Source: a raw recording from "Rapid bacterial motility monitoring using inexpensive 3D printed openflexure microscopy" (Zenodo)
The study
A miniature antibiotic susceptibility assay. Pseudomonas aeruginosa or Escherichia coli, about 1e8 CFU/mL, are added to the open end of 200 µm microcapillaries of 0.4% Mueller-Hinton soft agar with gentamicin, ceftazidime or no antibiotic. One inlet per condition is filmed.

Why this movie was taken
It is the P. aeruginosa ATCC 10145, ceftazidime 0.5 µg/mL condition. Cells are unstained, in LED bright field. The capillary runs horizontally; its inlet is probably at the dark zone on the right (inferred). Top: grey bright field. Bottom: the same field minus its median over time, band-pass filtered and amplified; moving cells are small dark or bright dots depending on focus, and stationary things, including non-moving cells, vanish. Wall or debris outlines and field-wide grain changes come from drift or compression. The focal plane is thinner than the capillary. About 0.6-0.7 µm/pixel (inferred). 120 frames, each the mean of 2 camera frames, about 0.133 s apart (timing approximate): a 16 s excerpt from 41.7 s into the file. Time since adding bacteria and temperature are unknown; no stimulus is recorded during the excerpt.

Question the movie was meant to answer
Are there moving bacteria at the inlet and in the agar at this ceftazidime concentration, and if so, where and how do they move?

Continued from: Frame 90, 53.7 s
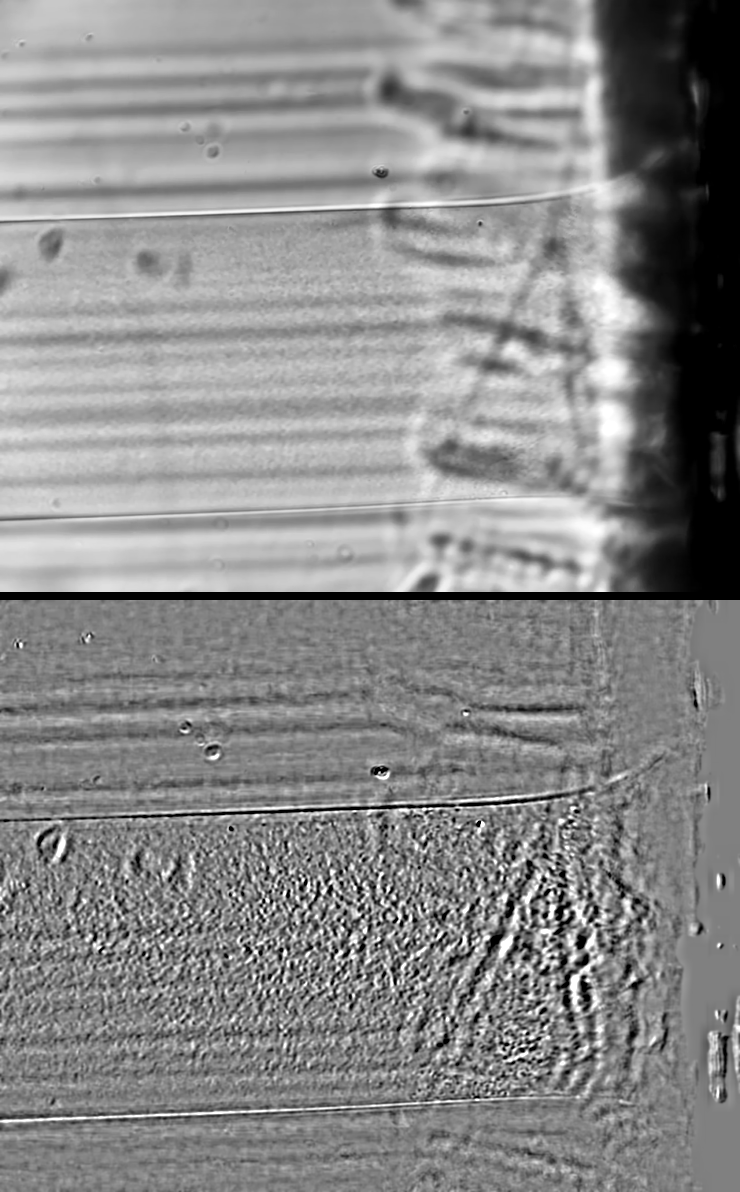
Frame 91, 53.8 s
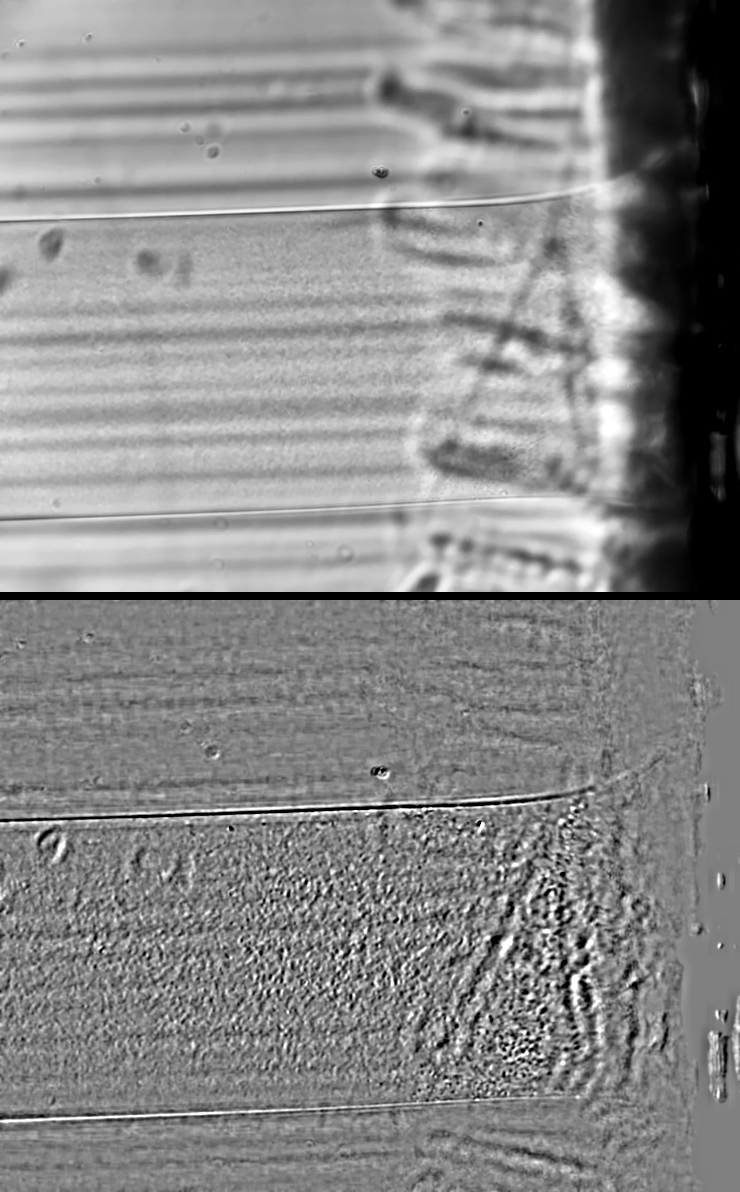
The bacteria at the mouth show no push into the gel, and hardly move in this step. Fine detail across the field sharpens again and structures outside the capillary fade further, as expected when the preparation settles after a nudge, but the lumen is still displaced and its grain, though weaker, remains. Such a field-wide change does not report cells dispersing.

The compact dots in the crowded corner become more distinct while keeping nearly the same arrangement. That is the return of focus rather than swimming: over 0.13 s a cell at typical swimming speed would move several micrometres and the pattern would not survive. The small knot by the opposite wall persists.

The oblique edge stays in place and matches a faint dark line in the bright field, so it is a fixed structure. Most distinct dots lie on its mouth side. If it is the gel surface, that would fit cells accumulating in front of the agar, but a cut or scratch in the plastic end could look similar.

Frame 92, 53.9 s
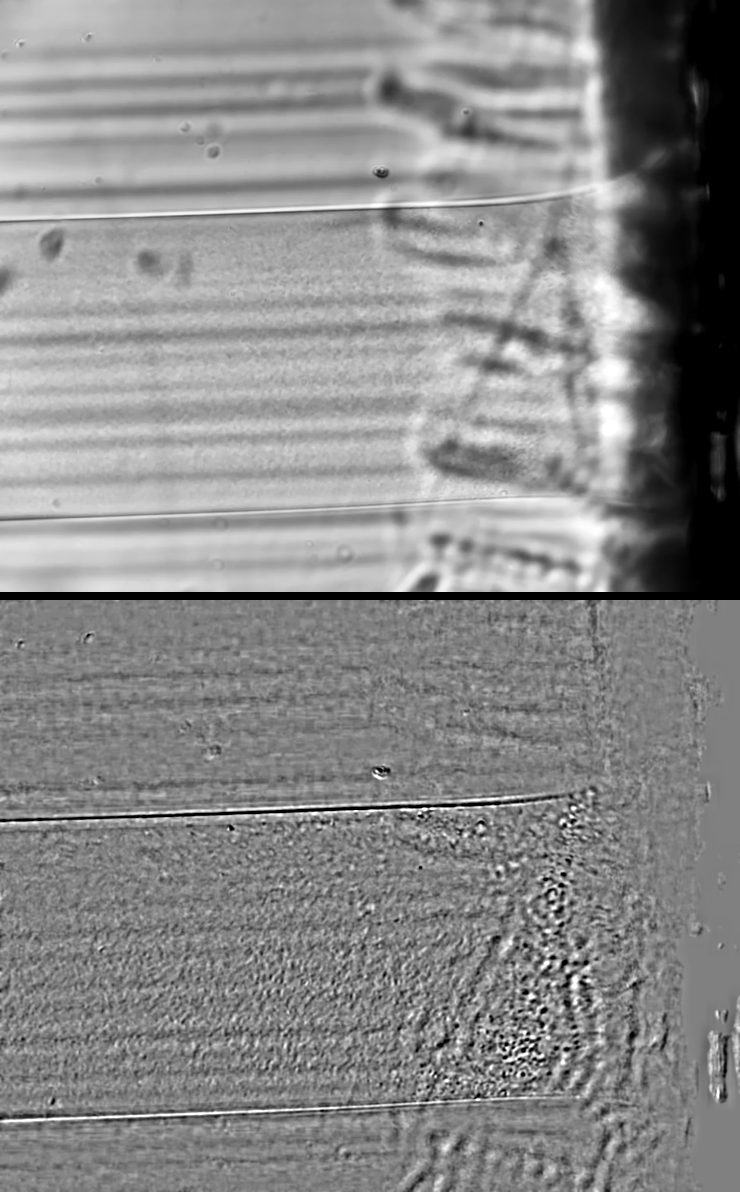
The cells again stand out as a band confined to the mouth, with no sign that they entered the gel during the disturbance. As the central grain and the oblique edge weaken sharply in this step, compact dots remain across mid-lumen and in the crowded corner, mostly on the mouth side of that edge and largely in the same places. Persisting while fixed texture fades marks them as separate from that texture, probably cells, but their near-unchanged arrangement shows that they are not running. The knot by the opposite wall also persists near the mouth.

Deeper along that wall, a patch of fine dots becomes clearer while the gel grain fades. Some of these may be cells that move, though the wall outline is still strong, so residual displacement could produce the patch, and its reappearance does not show inward travel. A tiny dark dot nearby in the gel stays exactly in place, so it is not a swimmer advancing.

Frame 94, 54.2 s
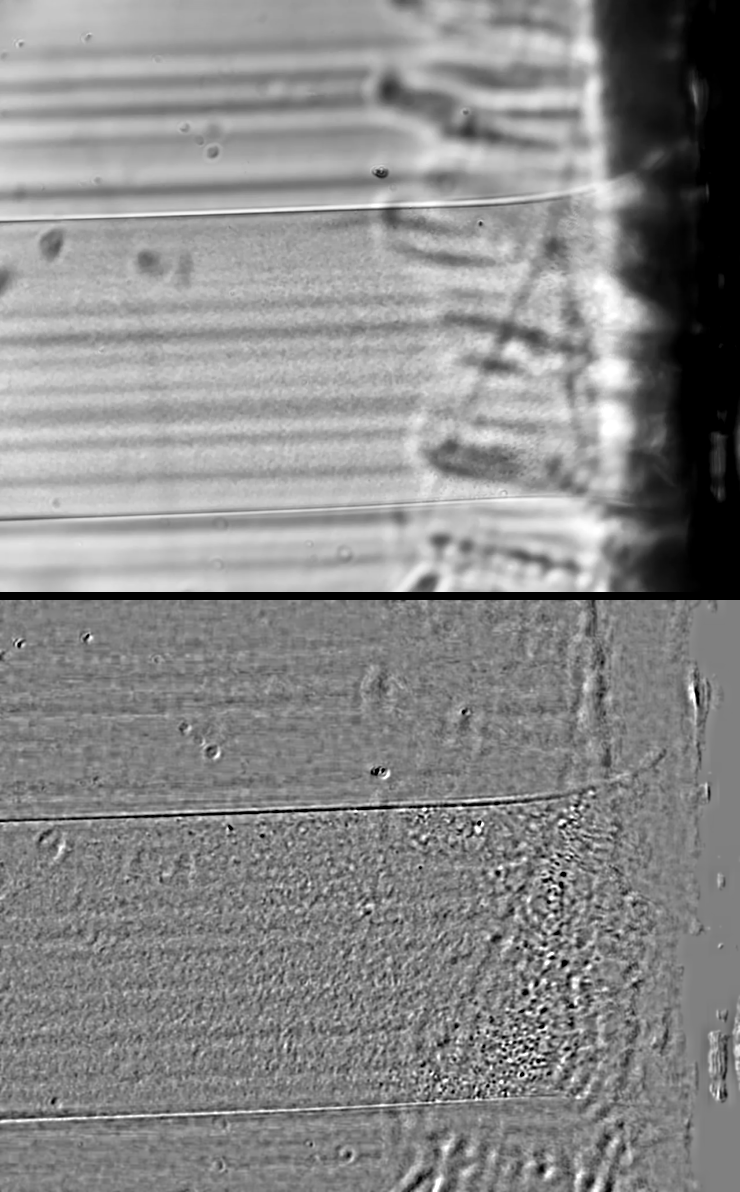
The cells still occupy the band at the mouth, and the gel beyond it shows no new travelling cells. A ring-like group in mid-lumen keeps most of its dots in place through 54.2 s, with only local shifts and faint arcs around it; nothing swims out of it. Debris and the inlet edge outside the capillary become outlined in the same step, so what changes around the group is partly another slight displacement of the preparation. The whole field still sits a few tenths of a micrometre from where it was before 53.5 s.

The crowded corner rearranges at its usual slow pace. Some dots lie along the wall just inward of where the oblique edge meets it, as a few fainter ones did at 53.9 s. This weakens my suggestion that the edge marks a gel surface holding cells back, but does not show that they crossed it during this interval.

The opposite-wall knot keeps a bright spot in place, which matches a fixed dark speck in the bright field and so is a stationary particle. The tiny dark dot in the gel has not moved.

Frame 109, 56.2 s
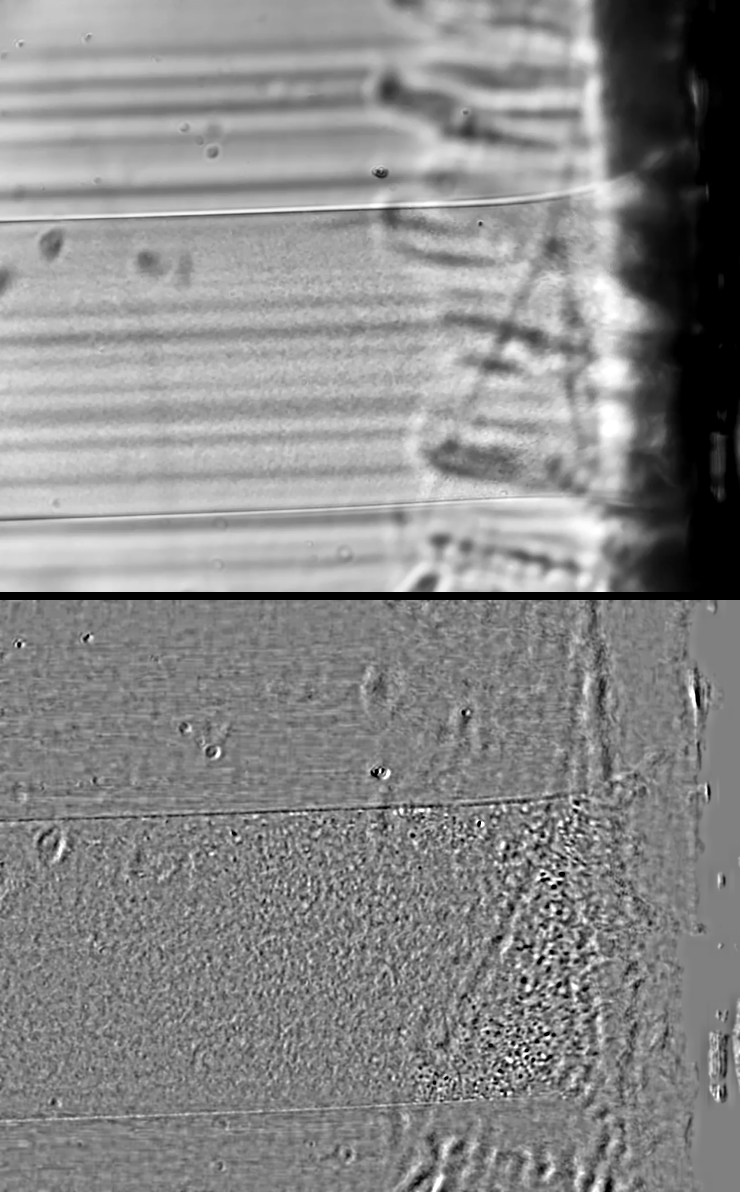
The cells hold the same steady state: dots across mid-lumen and in the crowded corner shuffle over a second or so, yet the band neither advances nor drains over two seconds. Much of the wedge's stronger contrast is now fixed structure, because the preparation has stayed slightly displaced since 53.5 s; only part of the pattern there is cells in motion.

The oblique edge becomes clearer again from about 55.5 s as the preparation creeps along the capillary, so its return is not a cell response. Dense dots still thin out close to it along much of its length, which is compatible with a physical boundary such as a gel surface, although a few dots still reach the wall near where the edge meets it.

Fine dots in the opposite-wall knot keep changing around the stationary particle.

By 56.2 s the wall outlines weaken while fine grain remains throughout the gel. The same displacement of static texture explains most of that grain, and nothing there visibly travels. Local cell motion thus persists at this dose without observed invasion.

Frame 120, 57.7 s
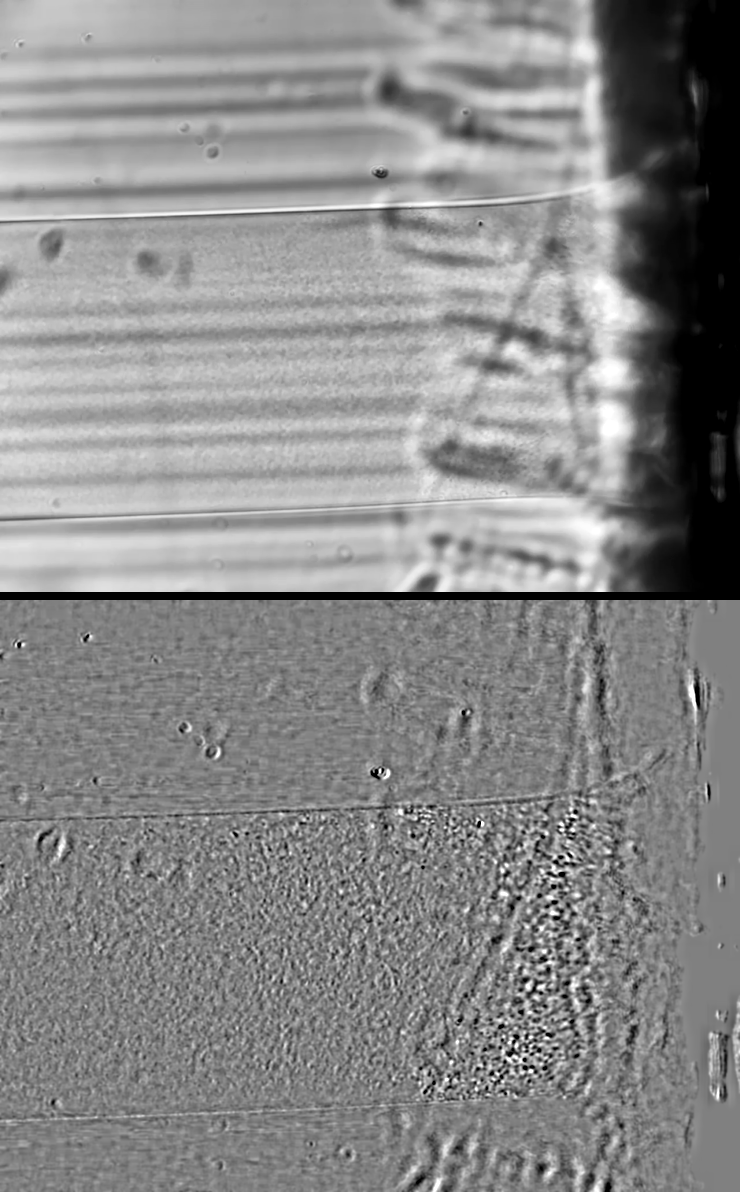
The cells end the excerpt still jostling in a wedge between the inlet and the oblique edge. Their motion is no faster than at the start: more than four fifths of the pattern survives a quarter of a second, and the fixed structures unmasked since 53.5 s account for roughly 60% of the wedge's contrast. With that fixed part set aside, moving dots are as active as before and their crowding still thins over about 20 µm on the mouth side of the edge. That supports, without proving, a physical limit to entry such as a gel surface.

The limit is not complete: toward the opposite wall, changing dots also lie inward of the edge, next to the knot. Cells may already occupy a wetter gap there, though I saw none cross. At the edge's other end, a dark dot stays fixed from about 56.8 s, either a stuck cell or part of the edge.

Deeper grain shows no resolved travel, so sparse or out-of-focus cells remain possible. Over 16 s at 0.5 µg/mL the crowd shows local motion at or slightly above diffusion, a single faint dot that travelled about 11 µm in the gel before 53.4 s, and no advancing front. With exposure time unknown, I cannot attribute that confinement to ceftazidime.

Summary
*Pseudomonas aeruginosa* swims with a polar flagellar motor that ceftazidime does not target; the drug blocks septal wall synthesis, so motility should outlast its first effects until cells filament or lyse. To invade 0.4% agar, motile cells must thread through pores that already average about 0.7 µm in 0.2% agar (PMC13188907).

From 41.7 s a dense population occupied an oblique band inside the mouth, thickest in one wall corner. Its dots jostled locally, moving about 0.8 µm in 0.7 s and 1.6 µm in 2 s, at or slightly above diffusion, with no shared direction and no advance of the inner edge through 53.4 s. The apparent thinning near 51.4 s and refilling by 52.1 s was an imaging change. Two bodies went farther than diffusion allows: one crept about 20 µm beside the crowded corner from 41.7 to 53.4 s, and one faint dot deep in the gel near the opposite wall travelled about 11 µm from 51.0 to 53.4 s. From 53.5 s a small, lasting displacement of the preparation unmasked gel texture and a fixed oblique edge; this was not a cell response. By 57.7 s the cells still jostled in a wedge, mostly on the mouth side of that edge, with a smaller changing knot by the opposite wall.

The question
Partly answered. Cells at the inlet move locally at 0.5 µg/mL, but this excerpt does not establish that most of them swim: about half of the dot pattern survives 0.7 s, and no sustained runs stand out from the crowd. Crowding could hide a minority of fast cells. In the same dataset's drug-free capillary, viewed in a sparser field, dozens of cells make straight runs of 15-68 µm at a median of about 16 µm/s; nothing comparable appears here. In the agar, one slow traveller at about 5 µm/s near the opposite wall (51.0-53.4 s) is the best evidence of a moving cell; no front advances, and static grain after 53.5 s could hide sparse cells. Crowding near the mouth also occurs at 4 µg/mL ceftazidime and 4 µg/mL gentamicin. With unknown exposure times and different fields, the comparison cannot show that 0.5 µg/mL ceftazidime limits swimming or invasion.

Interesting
1. The band slopes roughly like the oblique edge from 41.7 s, and dot density climbs over about 20 µm on its mouth side in every period, even after fixed structure is set aside. A gel surface may hold cells back, though a cut mark in the plastic end or a chemical gradient could contribute. Moderate confidence. Test with dyed agar, focal stacks and repeated drug-free capillaries.

2. Near the opposite wall, changing dots lie inward of the edge and the one traveller in the gel moved there. Cells may exploit a wetter gap between gel and plastic, making wall entry differ from true agar penetration. Low confidence, since it rests on one faint track and drift also unmasks fixed material. Test with fluorescent cells, non-motile mutants and gel bonded to the wall.

3. Cells at the mouth jostle but rarely run. They may be wedged in gel, resting, or slowed by crowding, low oxygen or drug; dots look compact, with no convincing filaments, so division inhibition is not visible. Low confidence because defocus hides length and crowding hides runs. Test by high-magnification, higher-frame-rate tracking beside killed cells, with length and growth measured over hours across doses.

